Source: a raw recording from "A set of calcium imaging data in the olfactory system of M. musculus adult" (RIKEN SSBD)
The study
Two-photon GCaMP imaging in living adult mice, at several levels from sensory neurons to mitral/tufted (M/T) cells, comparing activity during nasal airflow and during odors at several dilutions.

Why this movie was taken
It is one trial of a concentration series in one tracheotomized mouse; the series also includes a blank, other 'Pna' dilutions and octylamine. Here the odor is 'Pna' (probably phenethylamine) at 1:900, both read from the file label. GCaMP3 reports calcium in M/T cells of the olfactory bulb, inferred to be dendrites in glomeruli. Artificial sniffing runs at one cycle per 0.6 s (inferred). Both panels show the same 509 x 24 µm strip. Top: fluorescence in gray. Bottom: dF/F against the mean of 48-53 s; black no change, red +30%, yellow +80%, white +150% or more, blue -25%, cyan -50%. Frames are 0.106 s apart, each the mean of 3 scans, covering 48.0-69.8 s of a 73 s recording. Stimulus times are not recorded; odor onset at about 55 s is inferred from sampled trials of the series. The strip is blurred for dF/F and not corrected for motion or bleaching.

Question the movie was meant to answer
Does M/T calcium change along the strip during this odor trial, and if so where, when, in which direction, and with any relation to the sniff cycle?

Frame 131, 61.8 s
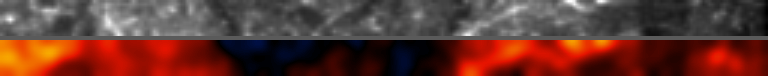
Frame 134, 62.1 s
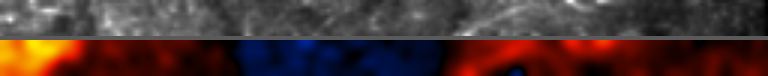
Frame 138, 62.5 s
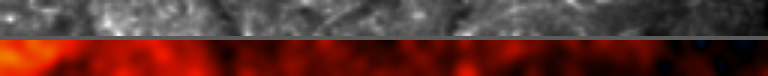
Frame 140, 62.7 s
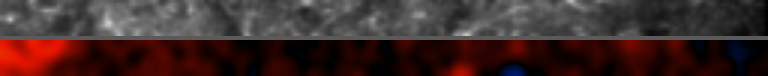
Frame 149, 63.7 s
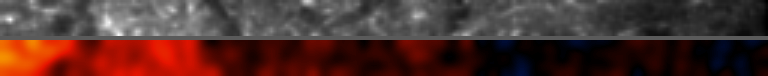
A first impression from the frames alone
The odor seems to leave a raised sniff gain: about six enlarged sniff-locked pulses over 3 s in tufts it did not excite. These tufts were suppressed early and then near mean during the odor. From 61.8 s they pulse to about +19–25% at roughly 61.8, 62.4, 63.1, 63.7, 64.3 and 64.8 s and fall nearly to mean between. Before the odor the same cycle swung only about 5–10% either side of mean. By 65.5–66.6 s the highs are back to about +6–10%. A one-shot offset burst would not give a train. A temporarily larger response to each airflow pulse would: disinhibition, sensory axons recovering from presynaptic inhibition, or residual odor in a range these receptors prefer. Which of these acts is inference. The train ends about 1 s before the neighbouring 0–55 µm glomerulus loses its response, so the two may share a cause.

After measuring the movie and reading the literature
After odor, baseline rises more than sniff pulses
When the odor ends, one patch of the mouse's smell-processing brain tissue brightens for about one to four seconds while still pulsing with each sniff; most of the brightening is a raised baseline, and the pulses were slightly larger than before the odor in this trial but not in two others.

Mitral and tufted dendrites in this strip pulse with each imposed breath even without odor, every 0.599 s. After the odor, the patch at 63-145 µm flashed in 6 of 6 cycles, to +18 to +23%, between 61.8 and 64.8 s. The reader proposed that the odor left a raised response to each sniff.

The flashes are real, but most of their height is baseline. Before odor the patch swings from -8.1 to +6.6%; in the last five flashes it swings from +2.8 to +19.6%. The floor rises 11 points and the peaks 13, and the swing grows from 14.6 to 16.7%. Because the swing falls to 0.71 of its pre-odor size during odor, its return looks like larger growth.

Some measurements favour the reader. Three of six swings exceed the pre-odor maximum; the six-cycle ratio is 1.21 (p=0.027), or 1.14 (p=0.069) without the offset step; and the fitted gain of 1.13 lies above all pre-odor and blank windows. A gain model tied to the pre-odor trough fails, but with a free floor it fits about as well as a raised baseline, if half or more of resting light scales with the rhythm. Light levels alone therefore do not separate the two.

The other trials limit the claim. The baseline rises after offset in 3 of 3 Pna trials and not in the one blank. The swing exceeds its pre-odor size in only 1 of 3: ratios 1.21, 1.01 and 0.91, blank 0.91. Octylamine is not informative, because the patch was already strongly excited. No frame repeats, lateral movement, saturation or neighbouring glow explains the rise, and averaging scans reduces all swings equally; z-motion is not independently controlled.

The best reading is an OFF elevation, mainly additive, with the rhythm returning to about its former size and perhaps overshooting in this trial. The mechanism is untested. An early dip of about 9% in 3 of 3 Pna trials suits rebound from inhibition; excitation of the same patch by dilute Pna and by octylamine suits lingering odor. Its end does not keep step with the neighbouring glomerulus.

Seconds-long OFF responses of M/T glomeruli, including rebound after suppression, are in print in PMC13066794. Separating baseline from per-sniff swing is the small part left. The likely source paper, Iwata et al. 2017, could not be opened.

At 165-285 µm fitted gain is 1.16-1.34 in 3 of 3 Pna trials and 0.86 in the blank, but per-cycle tests pass in 2 of 3 and blank windows reach 1.21, so it is only a lead. Repeated blanks and a recorded airflow trace would test it.

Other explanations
1. Raised sniff gain as the main cause (the reader's). For: ratio 1.14-1.21 here, above all null windows; free-floor gain fits as well as offset. Against: above pre-odor in 1 of 3 Pna trials only; floor rises nearly as much as peaks. About 15% as main cause; about 45% that a small real gain rise adds to the baseline in this trial.
2. One-cycle offset burst only. For: 1:8100 has a large burst at 61.2 s. Against: the mean stays up for seconds. Under 5%.
Causes of the elevation, not tested here:
3. Residual odor. For: G1 was above baseline late in odor at 1:8100 (+6.7%) and strongly driven by octylamine, so it is odor-sensitive. Against: its end does not track the neighbouring 0-55 µm glomerulus: half-times 65.25 vs 65.88, 63.45 vs 63.98, 63.13 vs 65.88 s. About 40%.
4. Rebound or disinhibition, central or presynaptic. For: early dip of -8.6 to -8.9% in 3 of 3 Pna trials and a smaller swing in odor. Against: at 1:8100 the dip had reversed before offset. About 40%.
5. Valve or flow change. For: bumps at 430-500 µm in the blank near 55.1 and 61.0 s (+9.7, +9.6%, SD 2.7). Against: G1 does not rise in the blank. Airflow was not recorded. About 7%.
6. z-motion or brightness change. For: it would scale mean and swing alike, by about 1.12 each, as seen here. Against: blank flat, region-specific, xy stable. About 5%. Bleaching goes the wrong way.

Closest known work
Nearest, PMC13066794 (opened): M/T glomeruli in awake mice, GCaMP6f; OFF responses opposed to ON responses last seconds, and rebound excitation of glomeruli after suppression is mentioned. Same: elevation after offset in a region dipping early in odor. Differs: awake, free breathing; the passages read do not separate baseline from per-sniff swing. That separation under imposed sniffing is all that is left here, and was not found elsewhere in the passages read.
PMC3578271 (opened): OFF responses in juxtaglomerular neurons and 2% of responding glomerular regions. Differs: cell classes, no sniff analysis in passages read.
PMC8059884 (opened): glutamate on M/T dendrites; tonic increases and increases outlasting odor; M/T suppression mostly follows reduced input. Differs: input signal.
PMC3610170 (opened): apparent offset responses can come from sniff bursts. Differs: sniff period here is fixed at 0.599 s.
PMC6597857 (opened): single artificial inhalations; no matching post-odor test in passages read.
Iwata et al. 2017: probable source, not opened.

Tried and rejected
Rejected: phase shift of the rhythm (0.00 to 0.01 s); glow from the 0-55 µm glomerulus and lateral movement; a common end with that glomerulus (gaps 0.6, 0.5 and 2.8 s). Withdrawn: trough-anchored gain model as a decisive test, since a free floor fits about as well; my earlier statement that only the first cycles exceed the pre-odor maximum (3 of 6 do); octylamine as a repeat. Halves of G1 at 1:900 both show six-cycle ratios of 1.20-1.21; 104-145 µm at 1:2700 gives fitted gain 1.11 although the whole region gives 1.00. A first fit at 0.605 s gave drifting phase; the measured period is 0.598-0.599 s.
Could not be run: airflow trace, odor sensor, reference channel, sensory axon imaging, repeats of the same dilution.

